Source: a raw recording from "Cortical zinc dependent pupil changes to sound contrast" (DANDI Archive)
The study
The authors play awake head-fixed mice background sounds (dynamic random chords) of equal mean level but narrow or wide level spread (low or high contrast), while imaging auditory cortex and filming the pupil. They test zinc released at cortical synapses using the chelator ZX1, ACSF vehicle, and mice lacking the zinc transporter ZnT3.

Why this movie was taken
It is one trial of many, not chosen for what it shows, from a ZnT3 wild-type male (AA0330, 41 days old) before any chelator. Two-photon imaging of right auditory cortex, 5 frames/s, 0 to 33.8 s. Viral GCaMP6f (CaMKII promoter, mainly excitatory neurons) brightens as calcium rises with firing. Left: fluorescence. Right: dF/F against each pixel's 25th percentile in the clip, -15.7% (black) to +100.7% (white); field-wide mottling there can be depth shift, not firing. No sound 0-4 s; high contrast (40-70 dB) 4-14 s; low contrast (50-60 dB) 14-24 s; no sound afterwards. Motion-corrected by the authors, smoothed over three frames, so timing is slightly blurred. Scale not recorded; eye not shown, no pupil values given; view may be rotated or mirrored.

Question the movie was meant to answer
Does fluorescence in auditory cortex change with sound onset, contrast switch or sound offset, and if so where and when?

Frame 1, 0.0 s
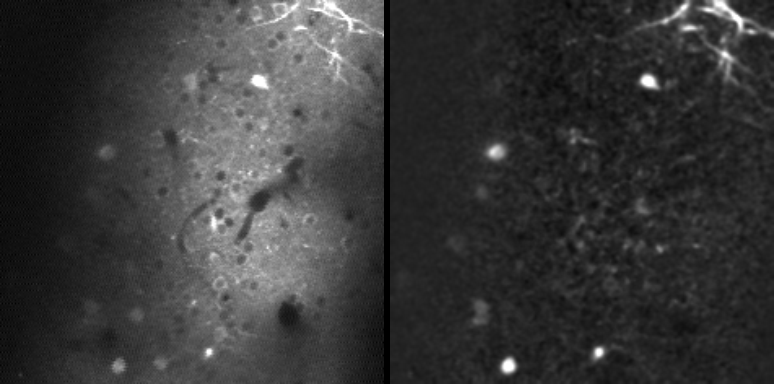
In this patch of auditory cortex, excitatory neurons pass sound information through dense glutamatergic connections, and GCaMP6f reports the calcium that enters them as they fire. Some neurons appear as rings because the sensor fills the cytoplasm around a dark nucleus. The haze between them is neuropil, the mixed axons and dendrites of many cells, and blood vessels cross it as dark, unlabelled channels. Many of the small dark discs are probably cells without sensor. In other work, ZnT3 loads zinc into vesicles at many glutamatergic synapses, and the released zinc tunes receptors and response gain. This wild-type mouse keeps that zinc, so the trial gives a baseline for how the network handles sound onset, a contrast switch and silence.

No sound has started, yet the network is already active in a sparse way. A few cell bodies and a branching arbor, probably the dendrites of one neuron, sit far above their own quiet level in dF/F, while most neuropil stays near its baseline. Their calcium rose before the clip began, so this is probably spontaneous or arousal-linked firing, or a remnant of earlier stimulation. Several of these somata look filled rather than ringed, perhaps from strong sensor expression, so their calcium may not decay normally.

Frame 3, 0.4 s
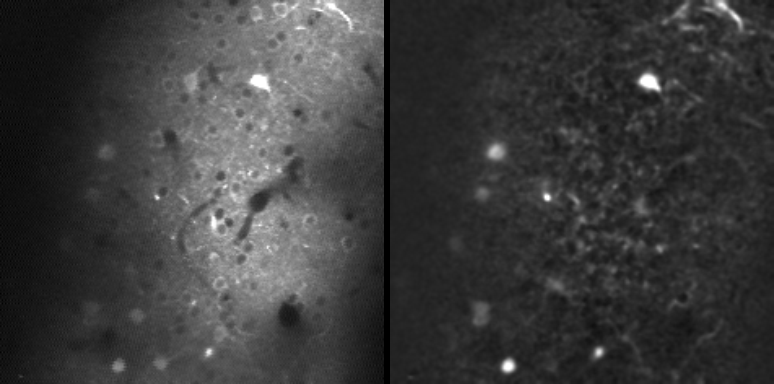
The neuron behind the branching arbor is probably clearing calcium after firing just before the clip began. Its fine branches lose about two thirds of their dF/F by 0.4 s, while the thickest segment, at the edge of the field, falls only from about 93% to 77%. Thin dendrites usually clear calcium faster because they have more membrane for their volume. The vessels stay as dark as before and the cell bodies and dark discs keep their outlines, so tissue movement is at most slight and is not needed to explain the fading.

Other processes brighten meanwhile: one beside the bright upper soma, thin fibres low in the field, and from 0.2 s a small spot left of the central vessel, which may be an active bouton or a cut dendrite. They are probably separate calcium events, though a small focus wobble could add to them. The brightest filled somata stay bright, with no new somatic transient clear among the ringed neurons.

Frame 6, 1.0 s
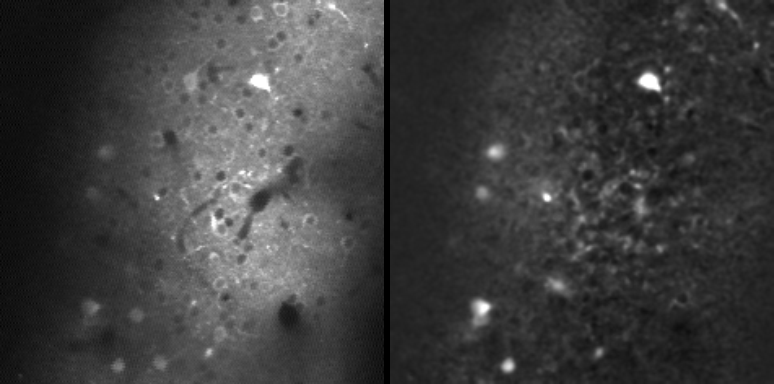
One excitatory neuron at the lower left probably fires spontaneously, three seconds before any sound. It is the upper of two touching somata, and its GCaMP6f signal climbs at each step from 0.4 to 1.0 s, reaching about 85% dF/F, while its lower partner and the nearby dim soma change much less. A rise over about half a second in one cell fits calcium building up during a short burst of spikes, although the three-frame smoothing blurs its onset.

The arbor keeps fading as its calcium clears, and the process beside the bright upper soma dims again. Fine processes by the central vessel brighten as the neuropil as a whole gains about 4% over the first second. Vessels and cell outlines change little, so more active axons and dendrites fit this better than a moving focal plane, though a small wobble may add to the mottling. No sound has been played; trials in two other mice of this study also begin with a neuropil rise, so something at trial start, perhaps arousal or scanner noise, may drive it. Most ringed neurons show no clear transient, so firing of somata in silence remains sparse.

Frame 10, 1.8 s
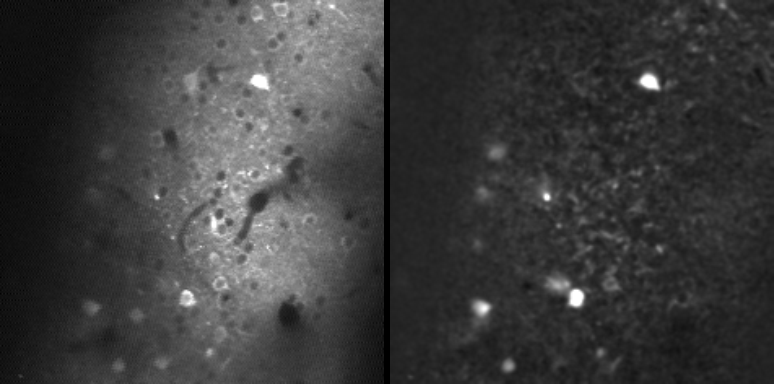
A second excitatory neuron fires a spontaneous burst, still more than two seconds before any sound. This cell, in the lower part of the field beside a hazy, moderately bright patch, is barely visible at 1.0 s. It appears as a faint ring at 1.4 s, then becomes one of the brightest cells in dF/F by 1.8 s. The ring marks calcium rising in the cytoplasm around the nucleus. So steep a rise in one cell, with little change next to it, fits closely spaced spikes better than a depth shift. The smoothing may have pulled its start slightly early.

A ringed neuron to its right becomes faintly clearer at 1.8 s; weak firing or focus could explain that. Fine processes around the central vessel fade while the curved vessel sharpens, so the focal plane probably wobbles slightly, with neuropil calcium also falling. The two dim somata farther left also fade, through calcium decay or focus. The lower-left neuron from my last note dims only modestly, as it would if calcium were clearing after a burst or spiking had slowed.

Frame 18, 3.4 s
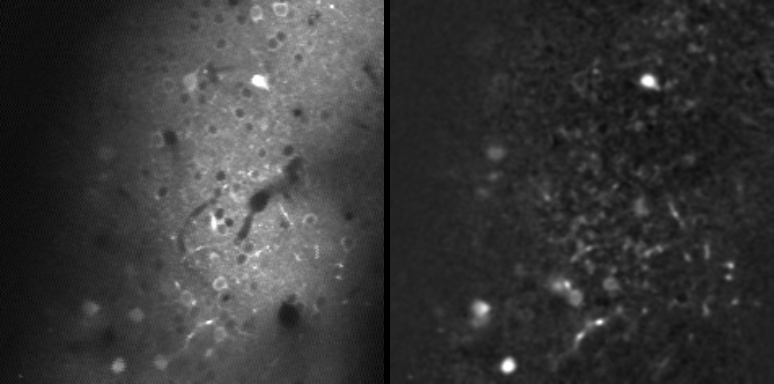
Several excitatory neurons fire one after another, still before any sound. The neuron that burst at 1.8 s has calcium high until about 2.2 s, loses about two thirds of it by 2.8 s and fades further, as buffering and extrusion clear the calcium. The ringed neuron to its right peaks near 2.2 s and then declines. This resolves my earlier doubt: its faint brightening at 1.8 s was probably the start of firing. A soma at the lower edge climbs from 2.4 to 2.8 s and stays high. Both members of the touching lower-left pair dip and then brighten again, peaking near 3.0 s; a second rise in the upper one supports real firing there. These staggered transients look like sparse spontaneous activity, not a synchronous response.

Between 2.8 and 3.4 s, a long beaded process low in the field rises from baseline to about 70% dF/F, with thin segments and spots right of the central vessel. Vessels and soma outlines hold steady throughout, so calcium in the dendrites or axons of one or more neurons explains this better than a depth shift.

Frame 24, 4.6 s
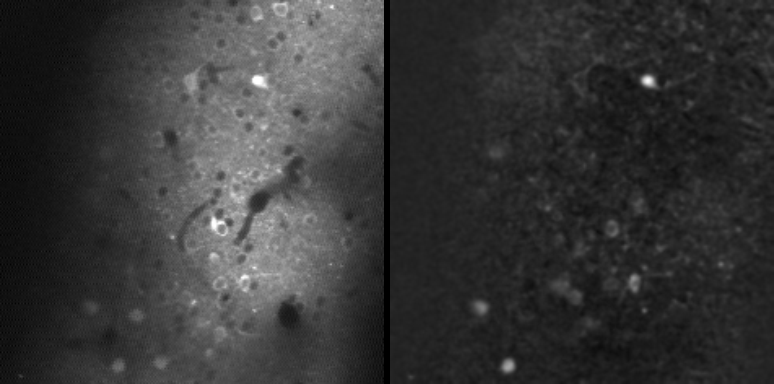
Sound begins at 4.0 s, and two ringed excitatory neurons then probably start firing. One lies beside the bright elongated cell between the curved and central vessels, the other just below the central vessel. Both are faint at 4.4 s and clear in dF/F by 4.6 s, when a thin process, perhaps a dendrite, also brightens beside the lower cell. Calcium rising in their cytoplasm fits a response to sound. Auditory cortex usually spikes within tens of milliseconds, so this slower rise may reflect spikes accumulating over several chords. Spontaneous firing, already seen here, or a focus change could also explain it.

The beaded processes peak at 3.4–3.8 s and begin to fall before the sound, while the tissue holds still, so calcium clearance fits their decline. From about 4.2 s the neuropil mottling flattens as the tissue begins to drift, perhaps because the mouse reacts to the sound; sounds do evoke small body movements in mice (PMC9905016). Neuropil gains nothing at onset, apart from a faint patch in the lower right, and instead dims slightly. In a trial from another mouse of this study, neuropil rises about 5% within half a second of onset, so a response that large would have shown here.

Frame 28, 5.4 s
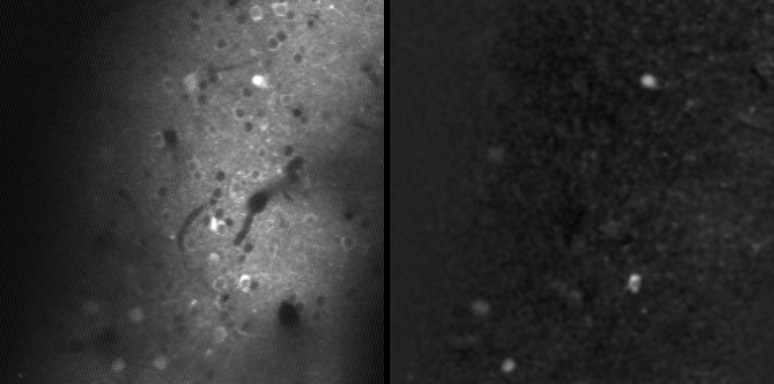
The two ringed neurons that lit up after sound onset now diverge while the high-contrast sound continues. The one beside the elongated cell holds its calcium until 4.8 s, then loses most of it by 5.2 s and is nearly at baseline by 5.4 s, which fits a brief burst followed by calcium clearance. The neuron below the central vessel stays bright throughout, so it probably keeps spiking, though the thin process beside it fades after 5.0 s. Transient and sustained responses to sound do coexist in auditory cortex, but one trial can't separate them from spontaneous firing.

Neuropil dims gradually, most clearly in the upper and central field. Fewer active inputs, through adaptation or inhibition, could do this. However, several filled somata dim too, the teardrop-shaped cell's outline fades, and dark edges sharpen near the right-hand vessels, so a depth shift probably contributes. No sustained field-wide response to the sound is visible.

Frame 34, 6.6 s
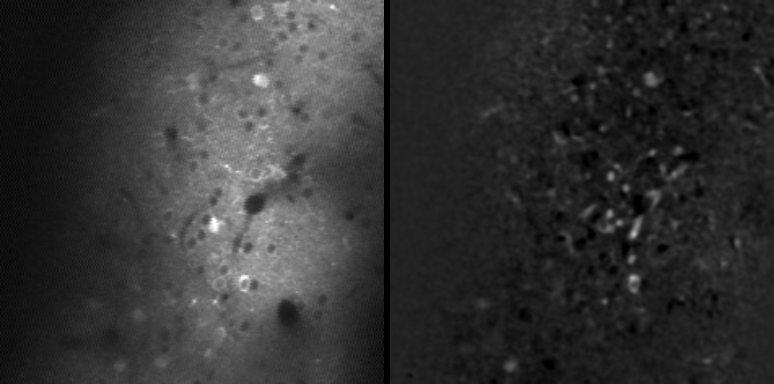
The mouse probably moves about 2.4 s into the high-contrast sound, shifting its cortex in depth so that different tissue comes into focus. From 6.2 to 6.6 s the lower limb of the central vessel and the curved vessel fade, many ringed neurons lose their outlines, and new dark discs and fine processes appear. The strongest evidence is that dF/F rises along the vessel's lower limb: blood carries no GCaMP6f, so neuropil above or below it must now fill that spot. The paired bright and dark patches are therefore mostly displacement, not a burst of firing. Running, licking or a posture change could cause this, and one trial can't link it to the sound.

Before the shift, the neuron below the central vessel stays active to about 6.0 s, then dims but remains ringed. The bright upper soma and the lower-left somata fade gradually too, through calcium clearance or early drift. A round patch over the neck of the central vessel brightens weakly near 5.8 s, as do stretches of the curved vessel and the limb's tip. Unlabelled vessels can't fire, so these are probably the first signs of the drift. No field-wide response to sound is clear.

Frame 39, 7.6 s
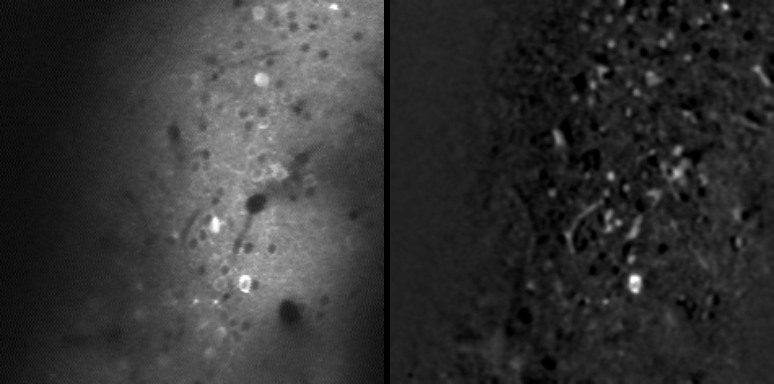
The excitatory neuron just below the central vessel probably fires a fresh burst, about 3.4 s into the high-contrast sound. Its ring stays only moderately bright until 7.2 s, then becomes the brightest cell in dF/F by 7.4 s and holds there at 7.6 s. A steep rise in one soma, while the dark discs beside it stay put, fits calcium entering with spikes better than tissue movement, though focus may add to it. This cell also brightened after sound onset, so its firing may be driven by particular chords, but one trial can't separate that from spontaneous bursts.

The cortex has not returned to its earlier depth. Paired bright and dark patches spread through the upper field, a straight vessel there sharpens, and dF/F follows the curved vessel's path, while the lower-left somata fade from view. The displacement therefore persists and keeps evolving, perhaps with posture, and still hides any weak field-wide response to sound.

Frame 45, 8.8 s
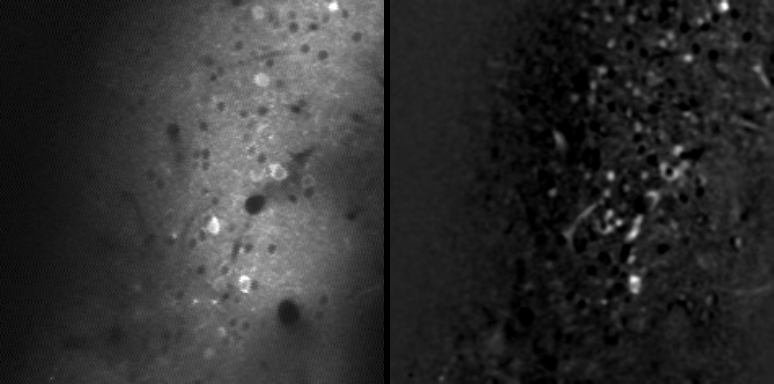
The excitatory neuron below the central vessel finishes its burst and begins clearing calcium while the high-contrast sound continues. Its dF/F stays near the top of the scale until about 8.2 s, so spiking probably continued past the steep rise. It then falls from 8.4 s, and by 8.8 s the soma is clearly dimmer. The dF/F along the vessel's lower limb just above it barely changes, which suggests a nearly stable local depth and favours calcium extrusion and buffering over lost focus. Because the sound did not change, the burst's end points to cell-specific drive, perhaps particular chords, or to spontaneous firing.

The displaced tissue mostly holds its new position, with slow drift. A neuron near the vessel's upper end resolves into a clear ring by 8.8 s, a faint fibre appears at the lower right, and neuropil dims at the upper left; focus could explain all three. No field-wide response to the sound emerges.

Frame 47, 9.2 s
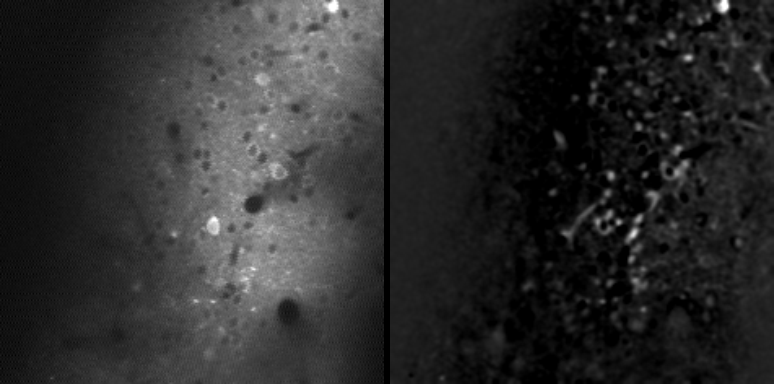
The cortex probably shifts in depth again, about 5 s into the high-contrast sound, carrying the neuron below the central vessel out of the imaged plane. Its bright soma fragments by 9.0 s, and by 9.2 s only small spots remain, probably bits of dendrite or axon above or below the cell. Calcium extrusion would dim a soma but leave its outline, so clearance alone doesn't explain this. That qualifies my last note: steady dF/F along the vessel's lower limb was not a reliable sign of stable depth, and lost focus may have contributed to the cell's earlier dimming.

Other cells fit this reading. A pale soma near the upper edge disappears, new dark discs emerge around it, and the elongated soma looks more evenly filled, as if cut at another level. Neuropil at the upper left also darkens, through focus or reduced input. The bright soma at the upper edge gains dF/F, from firing or better focus. No field-wide sound response separates from this movement.

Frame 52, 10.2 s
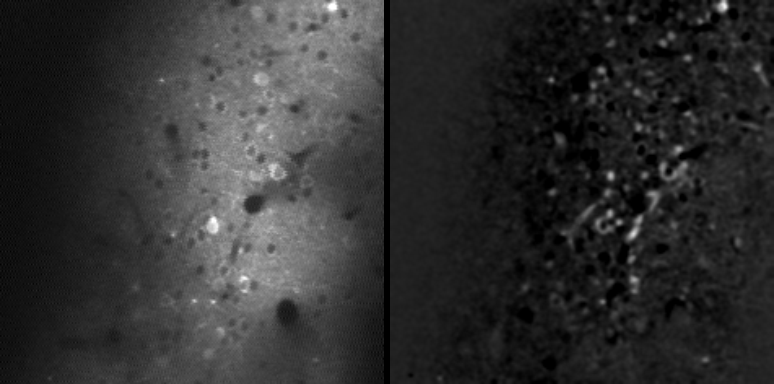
The cortex probably drifts part of the way back toward its earlier depth while the high-contrast sound continues unchanged. By 10.2 s the neuron below the central vessel is again recognisable as a small ring where only spots remained at 9.2 s, and the pale soma near the upper edge returns. Dim somata lower in the field and a hazy one beside the bright elongated cell also become clearer. Several separated cells reappearing gradually from about 9.6 s fits refocusing better than simultaneous bursts. It also supports my last reading that the lower neuron had left the plane, though some renewed firing in it can't be excluded.

Neuropil at the upper left, well below baseline at 9.2 s, recovers steadily. The depth change alone could do this, or synaptic input may be rising again. The recovery is incomplete, because dF/F still traces the curved vessel and the central vessel's lower limb, only slightly weaker. No sound-locked field-wide response is evident.

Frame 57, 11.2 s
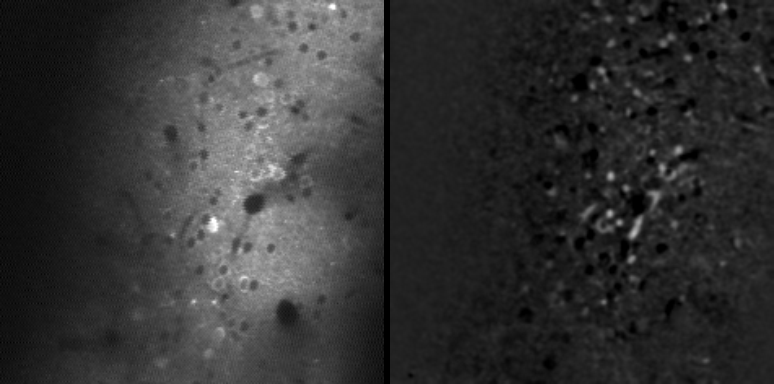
The cortex probably keeps drifting back, then nearly settles at an intermediate depth while the high-contrast sound continues. Most of the change comes by about 10.8 s: the straight vessel in the upper field sharpens again, the dF/F along the curved vessel shrinks, and the ringed neuron by the central vessel's upper end breaks into fragments. The view now matches that at about 6.6–6.8 s, just after the first jump, better than the view at 7.6 s or the original one. The tissue has thus come back to its first displaced position, and the persistent dF/F along the central vessel's lower limb agrees.

The neuron below this vessel now forms a clearer ring beside a second ringed neuron, yet its dF/F falls. A soma in focus with low calcium makes refocusing, not renewed firing, the better explanation for its return. The upper-left neuropil climbs back close to baseline and levels off as the drift slows, which also favours focus over rising synaptic input. No field-wide sound response emerges.

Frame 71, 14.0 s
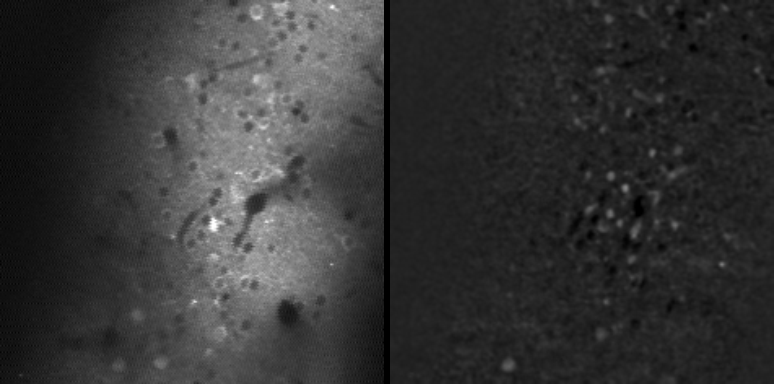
The cortex moves back toward its usual depth, so the pause at 11.2 s was not the end of the drift as I suggested. Most of the return falls between about 11.8 and 13.0 s, when the curved vessel and the central vessel's lower limb darken again and lower-left somata reappear. Paired bright and dark patches then flatten slowly across the neuropil, but weak dF/F still traces the lower limb, so the return is incomplete.

One excitatory neuron near the lower edge probably fired a burst during this move. It is absent at 11.6 s, among the brightest cells in dF/F by 12.2 s, and fades gradually through 14.0 s. Refocusing could explain its appearance, but neighbouring somata that return with it stay near baseline and remain visible as it dims. Calcium clearance therefore fits its decline better than lost focus. A hazier soma lower in the field also gains up to about 19% between 11.6 and 13.2 s and then slips back, through weak firing or focus.

The contrast switches only at 14.0 s, too late to have caused any of this. No field-wide activity accompanies the last seconds of high contrast.

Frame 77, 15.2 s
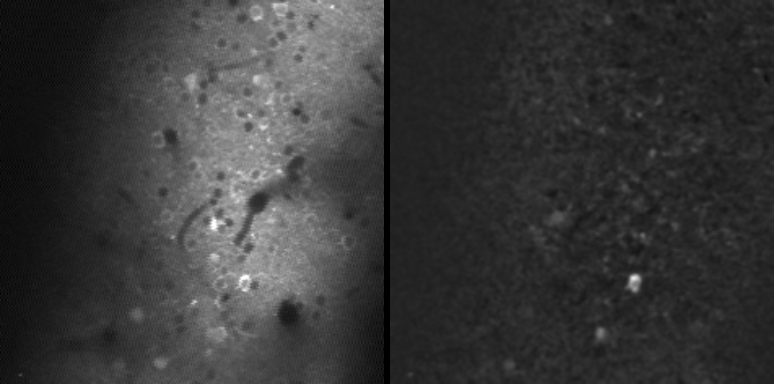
One excitatory neuron below the central vessel probably fires a burst soon after the switch to low contrast at 14.0 s. Its ring is faint at 14.2 s, climbs steeply from about 14.4 s, and is the brightest object in dF/F at 15.2 s. It appears to be the same neuron that brightened after sound onset and again near 7.4 s. The tissue is still refocusing as the rise begins, but the cell keeps brightening after its surroundings flatten, so calcium from repeated spikes fits better than depth. The switch may have driven it, but its earlier burst came without any switch, so coincidence remains possible.

The hazier soma lower down, weakly raised before the switch, brightens again to about 26%, while the lower-edge neuron that burst near 12 s fades toward baseline, as calcium clearance predicts.

The cortex meanwhile completes most of its return: the paired patches around both vessels largely vanish by 15.0 s. A haze left of the curved vessel gains about 20% between 14.2 and 15.2 s, perhaps a cell just out of focus becoming active. Neuropil rises by nearly 3% over the same second, gradually and in step with the refocusing, so a weak response to the switch can't be told apart from depth; no abrupt field-wide response emerges.

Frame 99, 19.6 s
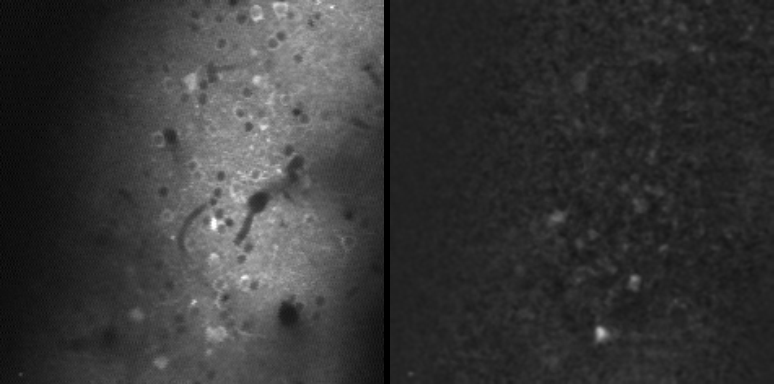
Two excitatory neurons follow opposite courses while the low-contrast sound continues unchanged. The neuron below the central vessel peaks near 15.4 s, loses over a third of its dF/F by 16.0 s, then rebounds slightly near 16.4 and 17.6 s before settling at a moderate level. GCaMP6f usually reports calcium clearance faster than this, so the cell probably keeps spiking intermittently at a falling rate. The hazier soma lower down stays near 28% until 17.0 s, doubles to about 60% by 17.8 s, and then holds near 50%. It is the brightest cell in dF/F at 19.6 s, which suggests a burst followed by sustained or repeated firing.

The haze beside the curved vessel condenses into a soma-like shape with a short process by 17.4 s and strengthens by 18.8 s. That supports my guess of an active cell near focus, though slow refocusing could also sharpen it. The teardrop-shaped soma brightens faintly too.

Vessels stay dark and steady, so large movement is unlikely. In other work, cortical gain rises after a switch to low contrast over fractions of a second (PMC10412650), faster than these changes, and a few cells in one trial cannot show it. The neuropil shows no field-wide rise.

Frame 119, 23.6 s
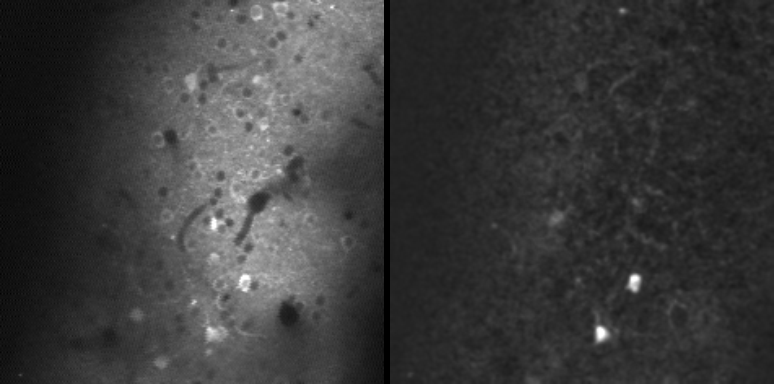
The neuron below the central vessel probably fires a new, strengthening series of spikes late in the low-contrast sound. Its calcium falls to about 11% dF/F by 20.4 s, then climbs stepwise from about 21.0 s to more than 70% at 23.6 s. No contrast change accompanies this rise, which makes coincidence a better candidate for its burst after the 14 s switch. The hazier soma lower down also gains calcium, and thin processes extending from it, probably dendrites, become visible, consistent with continued firing.

Fine processes in the upper field, including a long curved one, brighten together around 21.0 s and mostly fade by 23.6 s. They may be active dendrites or axons, but stronger mottling and a faint dF/F rim around the large lower-right vessel point to a small depth shift, or possibly vessel narrowing. The two lower somata keep rising as the mottling settles, which favours firing. Neuropil gains about 2–3% across the field between 20 and 22.4 s and stays there. The sound did not change, so slow arousal or a small focus drift is likelier than a response to it.

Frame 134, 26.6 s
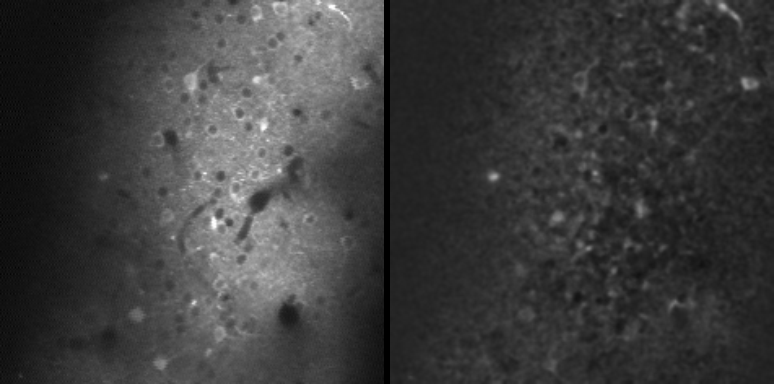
The two excitatory neurons low in the field lose their calcium together as the sound stops at 24.0 s. Both are still bright in dF/F at offset, fall by half within about 0.4–0.6 s and are near baseline by 25.8 s. Loss of sound drive followed by calcium clearance fits this speed and timing. The tissue also begins to shift at the same moment, so depth may add to the dimming, and these cells have risen and fallen during unchanged sound.

At the upper-right edge, thick branching processes, probably dendrites, light up from about 24.2 s and fade by 25.6 s. A differently arranged set lights up at 26.0 s, in much the same pattern as the arbor seen at the very start, and all but one thick segment is gone by 26.6 s. Such strong, local transients suggest calcium from spikes or dendritic events in two neurons. The first could be an offset response, while the second comes late enough to suggest spontaneous firing.

The hazy soma beside the curved vessel jumps from about 29% to 47% across the offset, through firing or focus. By 26.6 s a soma near the right edge brightens with a faint fibre running from its direction, and a small cell at the left brightens from about 25.2 s. Neuropil rises only about 2% around offset, starting with the shift, so no clear field-wide offset response emerges.

